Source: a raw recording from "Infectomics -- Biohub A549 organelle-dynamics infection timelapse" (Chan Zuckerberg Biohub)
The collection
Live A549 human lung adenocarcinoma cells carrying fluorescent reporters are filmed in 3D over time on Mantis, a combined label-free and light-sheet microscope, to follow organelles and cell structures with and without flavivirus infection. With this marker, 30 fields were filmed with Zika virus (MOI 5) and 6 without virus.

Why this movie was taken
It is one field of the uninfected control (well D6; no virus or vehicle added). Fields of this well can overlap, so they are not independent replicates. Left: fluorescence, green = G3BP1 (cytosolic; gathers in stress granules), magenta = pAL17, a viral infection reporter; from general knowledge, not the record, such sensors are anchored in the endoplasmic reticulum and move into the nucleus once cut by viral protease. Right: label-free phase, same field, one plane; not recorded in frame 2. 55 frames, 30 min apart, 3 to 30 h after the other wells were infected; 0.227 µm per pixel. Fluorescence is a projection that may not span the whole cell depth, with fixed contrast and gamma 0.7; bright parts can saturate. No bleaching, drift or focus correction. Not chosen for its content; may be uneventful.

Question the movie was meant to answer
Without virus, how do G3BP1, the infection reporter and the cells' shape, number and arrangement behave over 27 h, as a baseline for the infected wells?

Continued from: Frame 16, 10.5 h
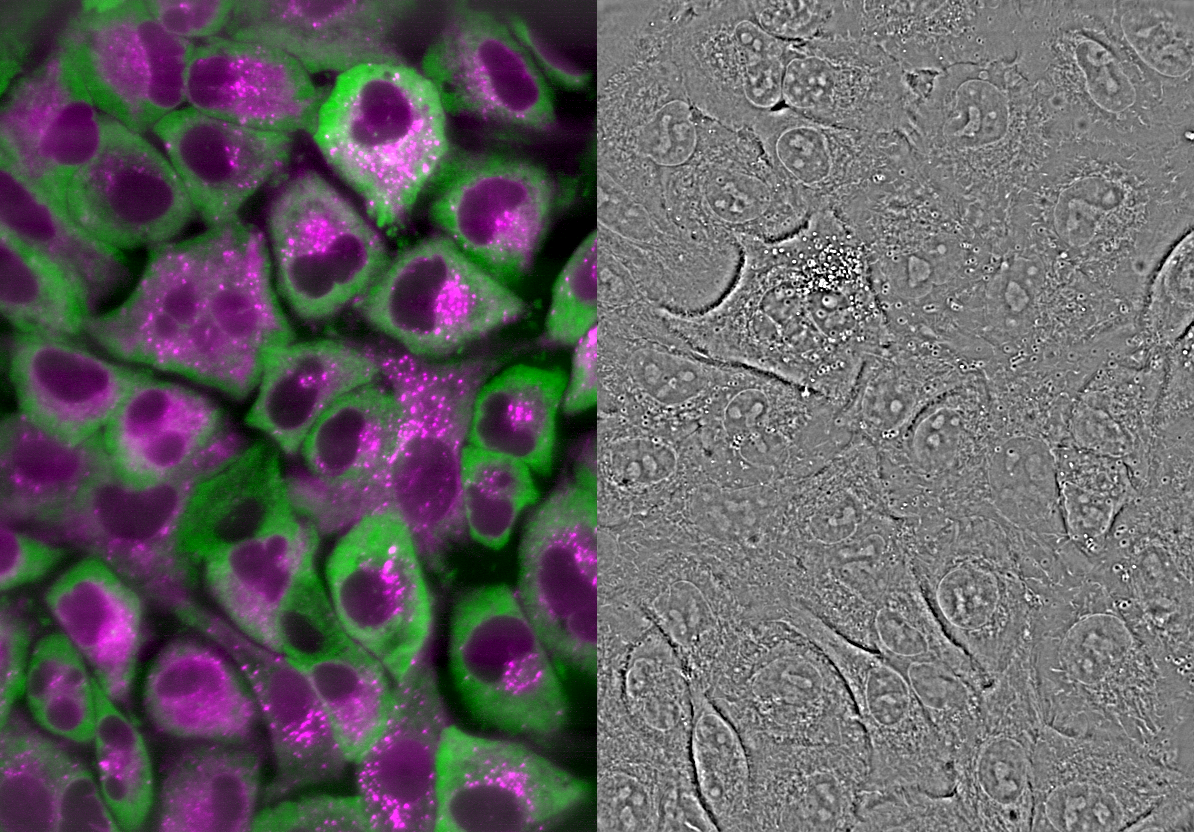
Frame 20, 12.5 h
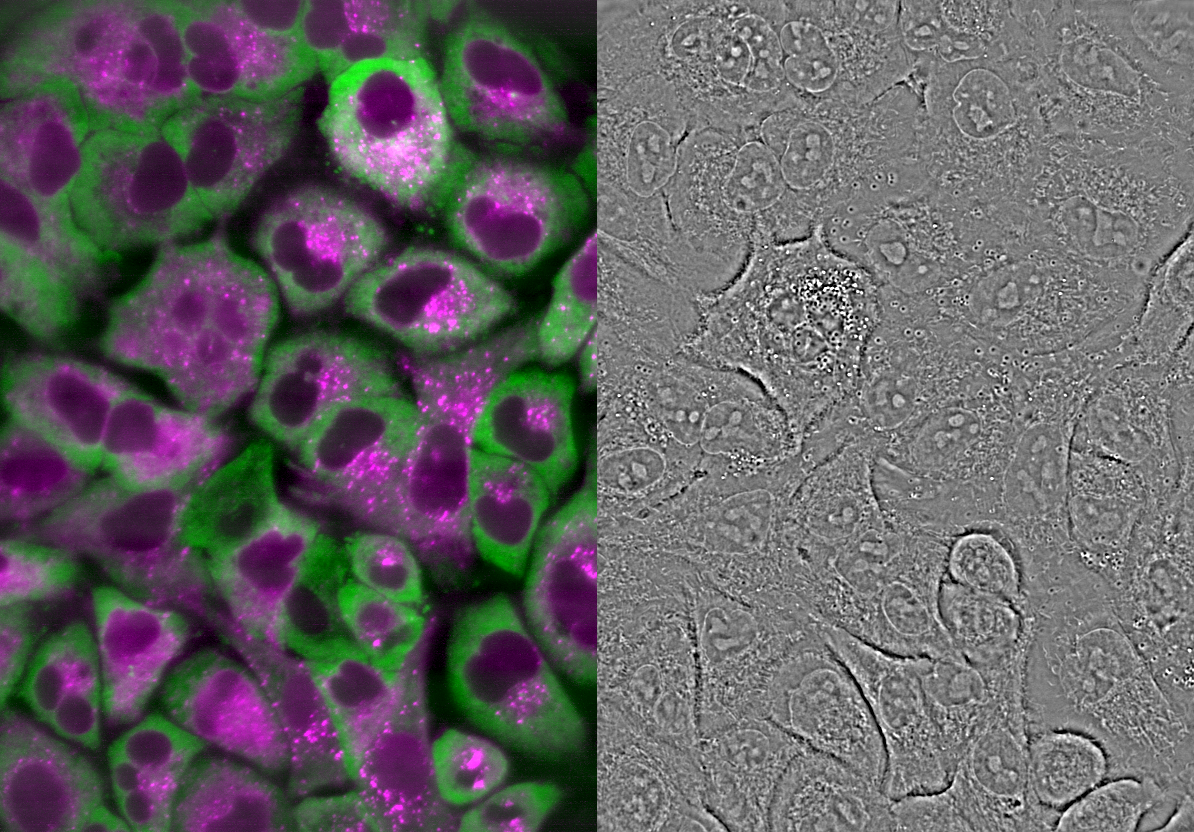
Proliferation continues, and a second multinucleate cell probably forms. In the upper left, the border between the left product and the third body at the top edge is gone by 11.0 h, and two or three overlapping nuclear profiles lie inside one outline through 12.5 h. A regressed furrow would explain this, although one cell lying over another cannot be excluded. The pAL17-rich cell from the start also keeps one outline around clustered nuclear profiles, so its cytokinesis failure has lasted several hours.

A G3BP1-rich cell low in the sheet is flat at 11.5 h and a sphere at 12.0 h, with pAL17 groups flanking a zone free of pAL17, probably the chromosomes. By 12.5 h it is two compact daughters with nuclei. The lower-right cell has a thickened edge and no nuclear outline at 12.0 h, and two rounded products by 12.5 h. G3BP1 stays diffuse in both.

pAL17 haze spreads over part of the nucleus of a lower-left interphase cell. Its brightest part lies beside the intact nucleus, over a zone that phase shows packed with granules and where G3BP1 is also reduced, so organelle-rich cytoplasm overlapping the nucleus is a likelier source than cleaved reporter inside it. Meanwhile the nucleus of a central pAL17-rich cell has darkened.

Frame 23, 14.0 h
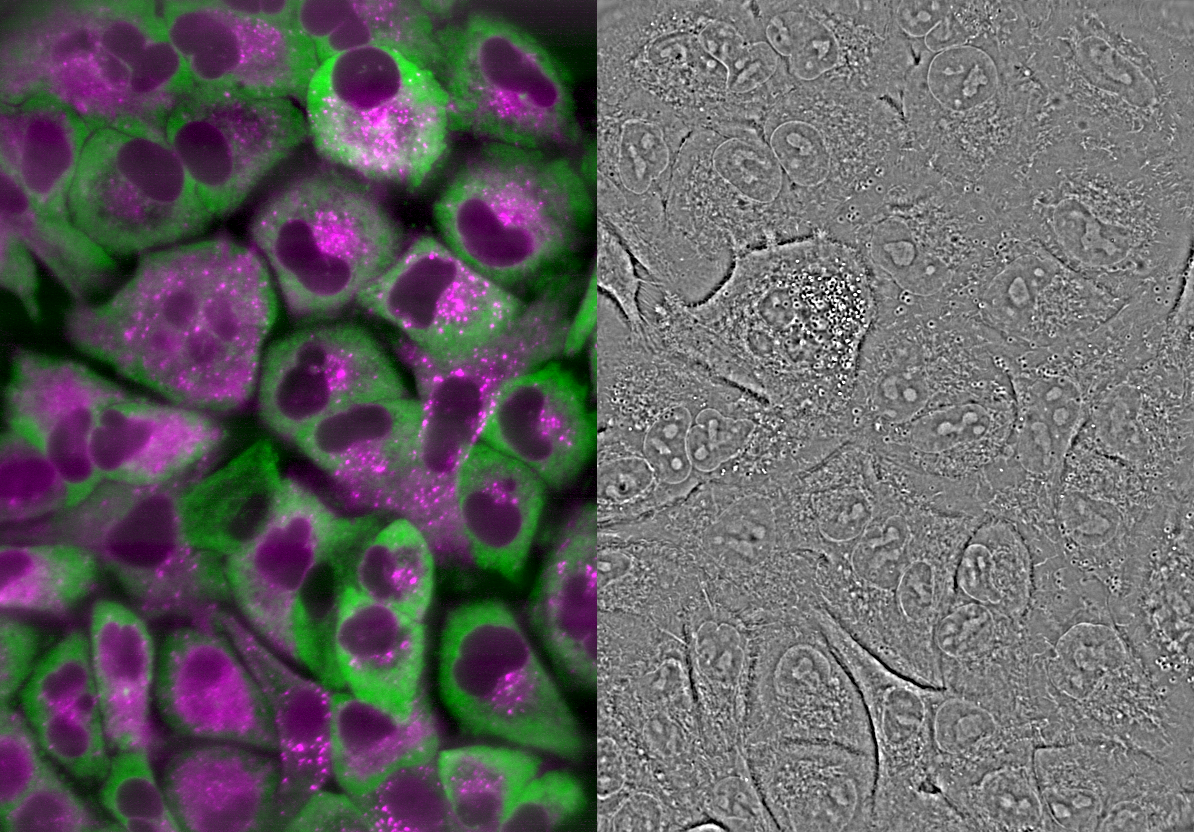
The recent daughters finish returning to interphase while division continues. The G3BP1-rich daughters are compact at 12.5 h. The lower one flattens first while its sister stays rounded at 13.0 h, and by 14.0 h both are spread with larger nuclei that exclude G3BP1. Their nuclei probably swell as chromatin decondenses and nuclear import resumes. The lower-right pair has flattened too. In the bottom-left corner, a flat cell rounds into a sphere at 13.0 h, and two nucleated cells, probably its daughters, lie there by 14.0 h.

In the pAL17-hazy lower-left cell, the nucleus is now a dimmer zone beside the brightest haze, matching its phase outline. This weakens nuclear entry as an explanation and favours thick or overlying membrane-rich cytoplasm.

The multinucleate cell keeps its clustered nuclei, but its spiky, concave margin has smoothed and its refractile granules are packed along one side, so it is still remodelling and adherent, with no sign of death. No stress granules are evident.

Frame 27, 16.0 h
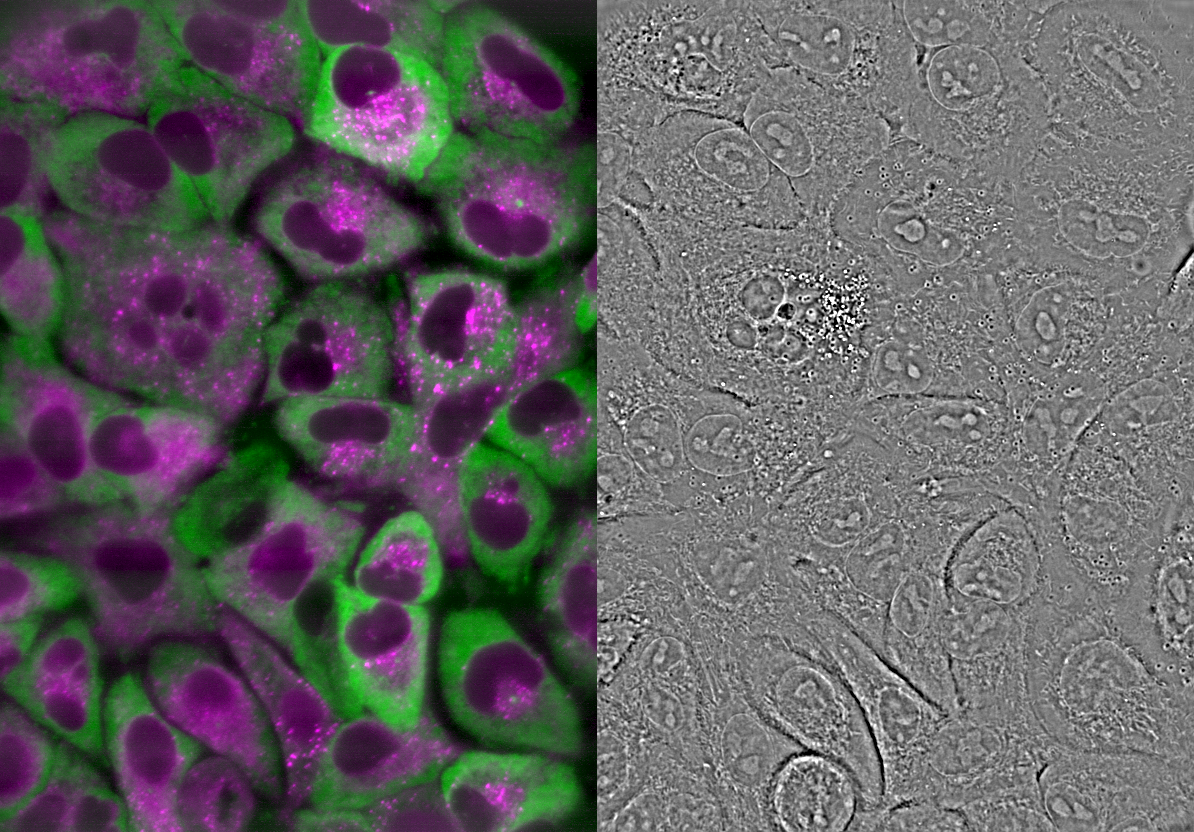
The multinucleate cell keeps spreading rather than dying or attempting another division. Its thick, spiky phase margin disappears by 16.0 h as it flattens, and its pAL17 haze dims, probably because the same material covers more area. About four nuclear profiles now surround a small gap that excludes both markers and coincides with vacuole-like structures in phase. My earlier count of two or three was therefore probably too low; unequal chromosome sets from the failed multipolar mitosis could have formed several nuclei or lobes.

A central pAL17-rich cell retracts its pointed ends, becomes compact by 15.0 h and is angular again by 16.0 h. Its nucleus stays intact throughout, so this is migration or adhesion remodelling, not mitosis. At the bottom, another cell becomes a bright-edged sphere by 16.0 h, probably entering division.

Several interphase cells carry one or two tiny G3BP1 foci beside the nucleus. In one right-hand cell a focus seen since about 11 h is now sharp, at two to three times the local cytoplasmic level, and it sits in the nuclear hollow within the pAL17 cluster. The large G3BP1-rich lower-right cell has a similar one. One spot at that place suggests G3BP1 near the centrosome or a local aggregate rather than scattered stress granules, but no centrosome marker tests this.

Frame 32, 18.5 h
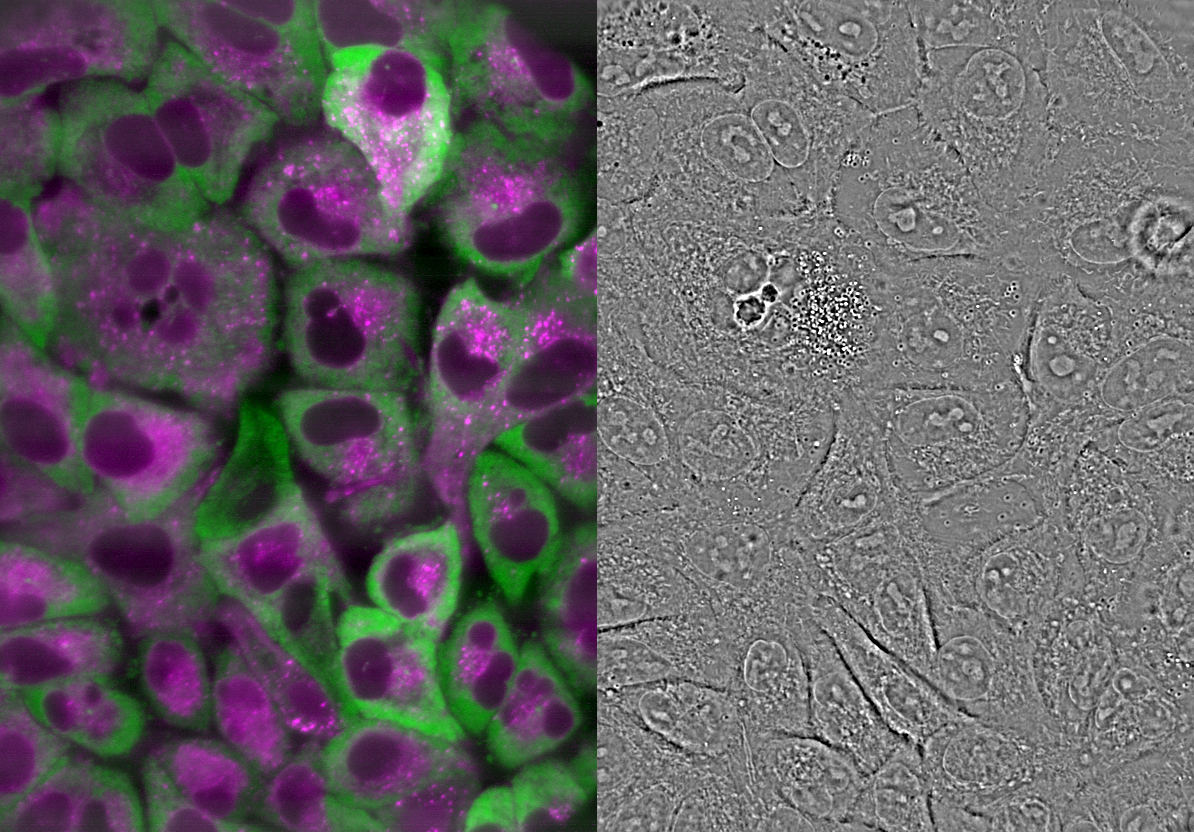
Division continues low in the sheet. The bottom sphere yields two products by 16.5 h, confirming it was mitotic. A pAL17-hazy cell beside it loses its nuclear outline by 16.5 h, becomes two spheres by 17.0 h, then flattens. Haze overlaps both daughters' re-formed nuclei at 18.0 h. By 18.5 h one nucleus is clearly a pAL17-dimmer area set to one side of a granule-packed zone in phase, so the haze probably belongs to organelle-rich cytoplasm that overlaps nuclei while the daughters are still compact.

The large G3BP1-rich cell at lower right rounds up at 17.0 h and divides by 17.5 h. Its daughters respread with lobed or multiple nuclear profiles, possibly from imperfect chromosome segregation or nuclear reassembly.

A G3BP1-rich neighbour contracts around 17.0 h, leaving G3BP1 dots outside its margin, then respreads. Its intact nucleus argues against mitosis, and the dots are probably blebs or retraction-fibre remnants.

In the multinucleate cell, the vacuole-like structures among the nuclei grow more refractile, perhaps through vacuole swelling or degradation, but the cell stays spread. The right-hand cell's juxtanuclear G3BP1 focus persists in every frame to 18.5 h, so it is a stable structure of that interphase cell rather than a passing condensate.

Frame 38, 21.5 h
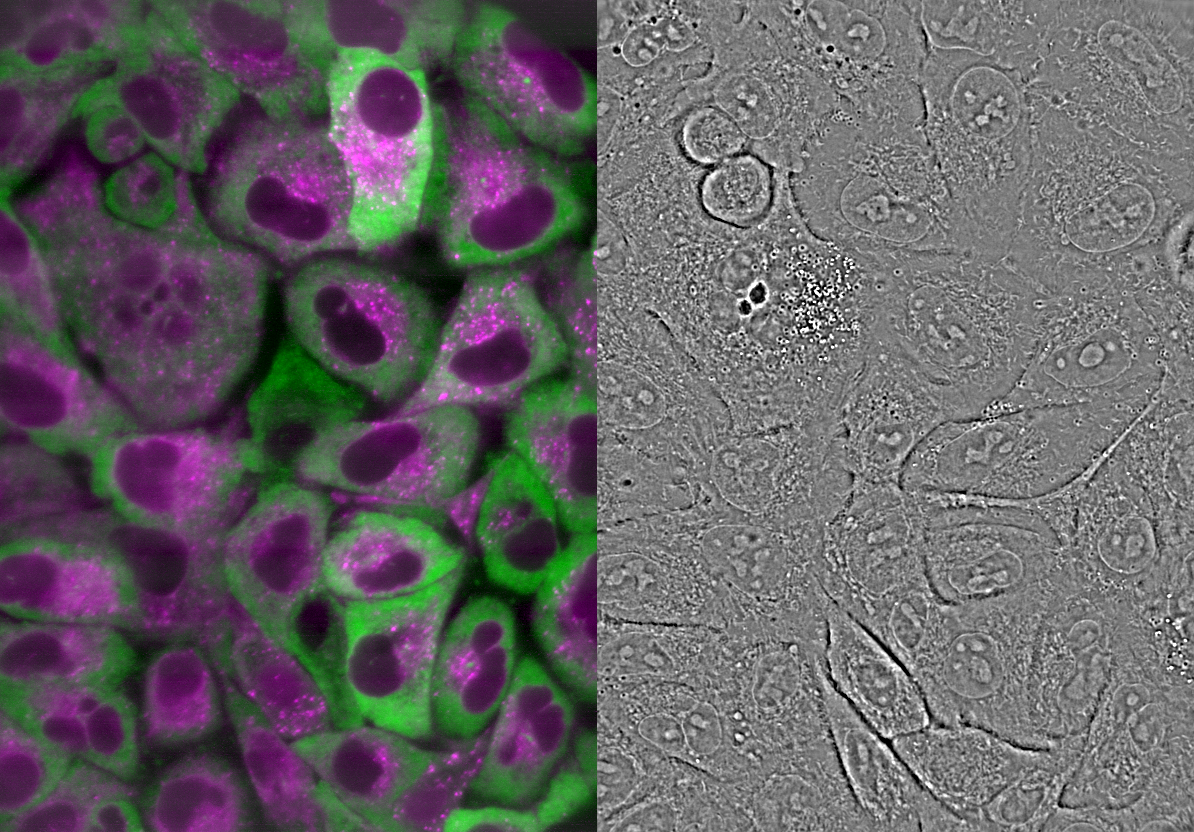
The sheet is still cycling, but much of this interval is cells repositioning as neighbours press on one another. In the upper left, one of two cells with touching nuclei stays flat until 20.5 h, is a sphere by 21.0 h and is two compact daughters by 21.5 h. Its neighbour's nucleus stays intact, which argues that these were two cells rather than one binucleate cell, since nuclei sharing cytoplasm usually enter mitosis together.

Beside the multinucleate cell, a thin, G3BP1-rich, pAL17-poor cell broadens into the adjacent gap. The G3BP1-rich cell that contracted at 17.0 h extends a ragged margin around 19.0 h, then elongates with its nucleus intact, supporting protrusion and adhesion remodelling. Between neighbouring cells, a flat pAL17-containing cell or process narrows to a refractile strand, probably squeezed as they spread.

The multinucleate cell persists while its vacuole-like structures fluctuate in size, so my suggestion of progressive degradation is weakened. No scattered stress granules are evident, and the right-hand cell keeps its single juxtanuclear G3BP1 focus. In the lower pAL17-hazy daughters that divided at 17.0 h, haze increasingly separates from the dim nuclei as the cells flatten, which favours overlapping cytoplasm.

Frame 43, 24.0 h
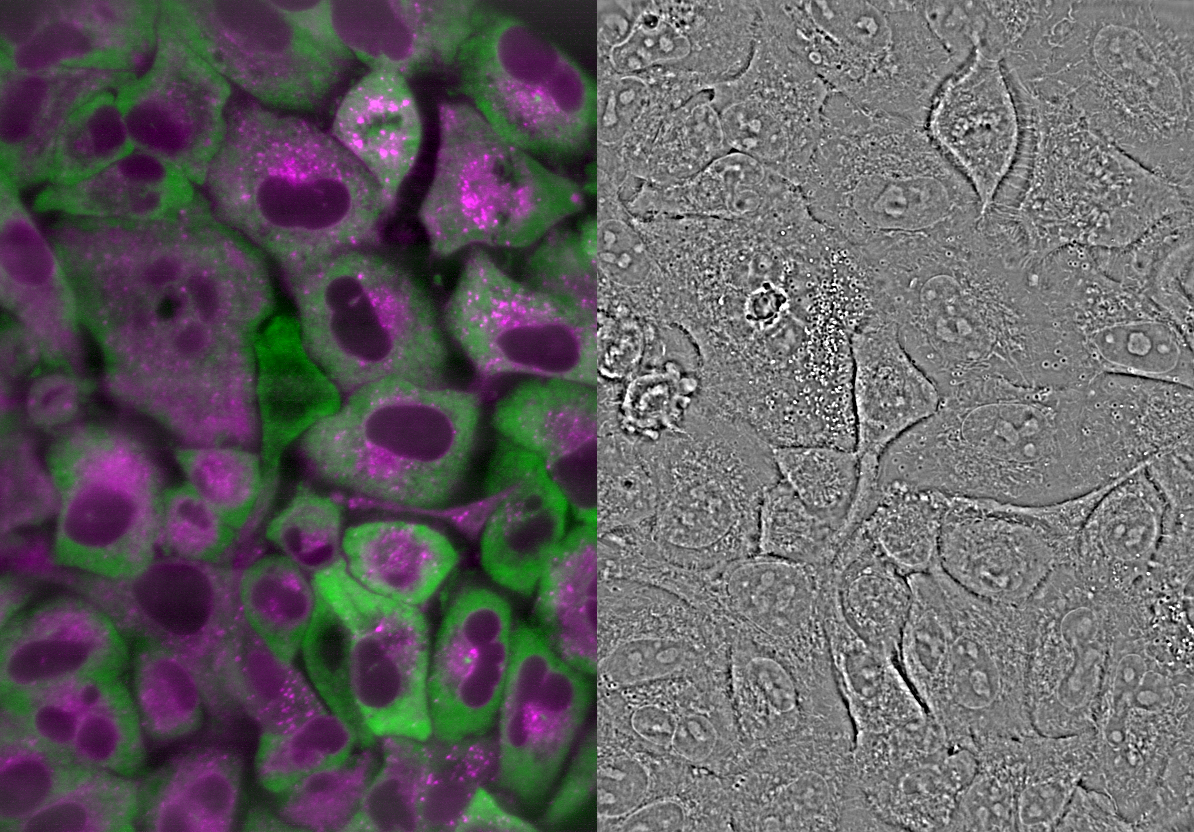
Mitosis comes in a burst, and it reaches the brightest G3BP1 cell. Two cells below the multinucleate one, flat at 23.0 h, are spheres crossed by bar-like chromosome plates at 23.5 h and compact daughter pairs by 24.0 h. One mother had carried the ambiguous pAL17 haze over its nucleus; such haze evidently did not block division.

The brightest cell's nucleus is indented by pAL17 at 23.5 h. By 24.0 h it has contracted, leaving parallel retraction fibres, and pAL17 clumps surround a dark zone, probably chromosomes. Its right-hand neighbour has also lost its nuclear outline. Both are probably in early mitosis; the brightest cell's dimming may reflect rounding beyond the projected depth.

At the left edge, a nucleated cell becomes two blebbing bodies by 24.0 h. Cytokinesis seems likely, but apoptosis remains possible until they respread or fragment.

The multinucleate cell extends downward while its vacuole-like structures coalesce into a rough-edged ring. The earlier upper-left daughters have flattened, and no stress granules are evident.

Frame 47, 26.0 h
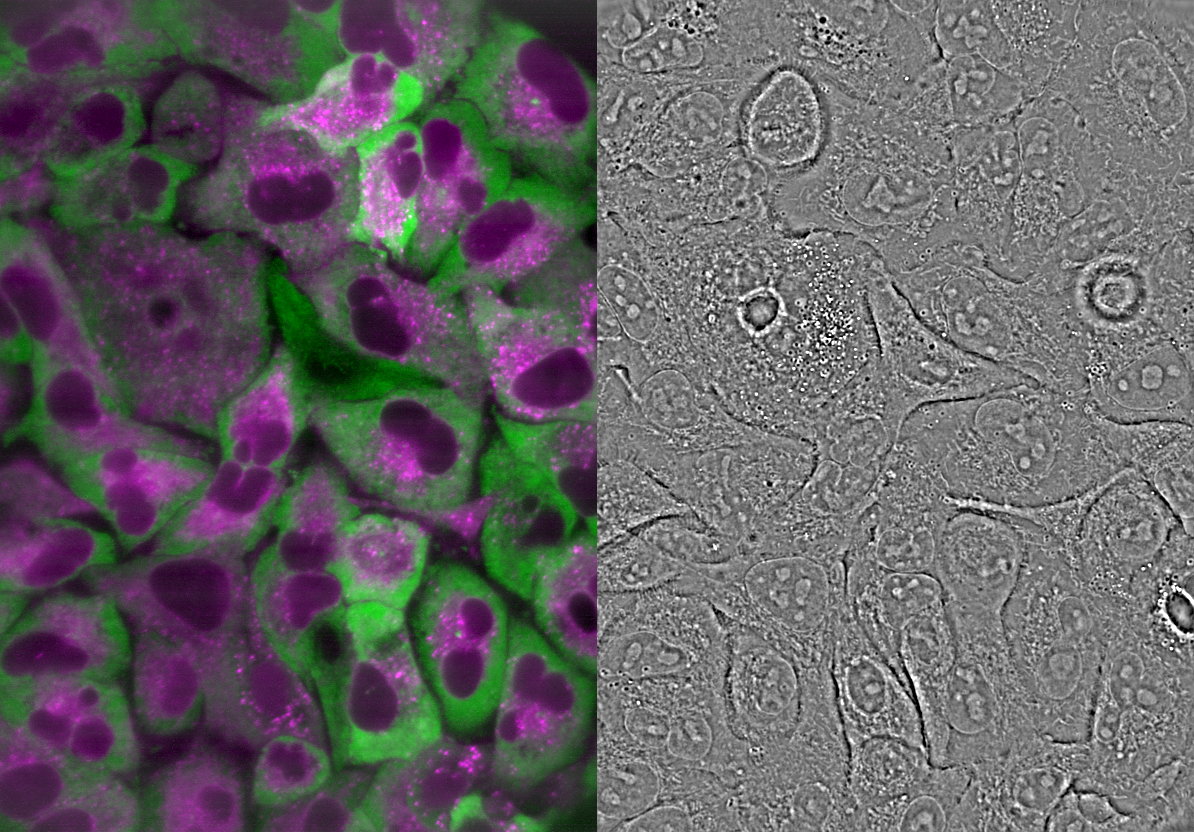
The mitotic burst completes. The brightest G3BP1 cell divides by 24.5 h, and G3BP1 brightens again in the daughters, consistent with its dimming having come from rounding. Its right-hand neighbour becomes two blebbing bodies with retraction fibres at 24.5 h, then two flat, nucleated cells by 25.0 h. The left-edge blebbing bodies are also replaced by spread cells, favouring cytokinesis over apoptosis. A lower-left cell completes division by 25.0 h.

In the upper left, the apparently undivided partner of the earlier touching-nuclei pair is a sphere at 26.0 h with a central pAL17-poor band, probably a metaphase plate. Its separate timing supports two cells rather than one binucleate cell.

Several new daughters have lobed or multiple nuclear profiles, possibly from missegregation or uneven nuclear reassembly. A central interphase nucleus also goes from oval to two-lobed without division, with pAL17 in the notch; compression or premitotic indentation could explain this.

The multinucleate cell stays spread around its fluctuating vacuole-like ring. No stress granules are evident.

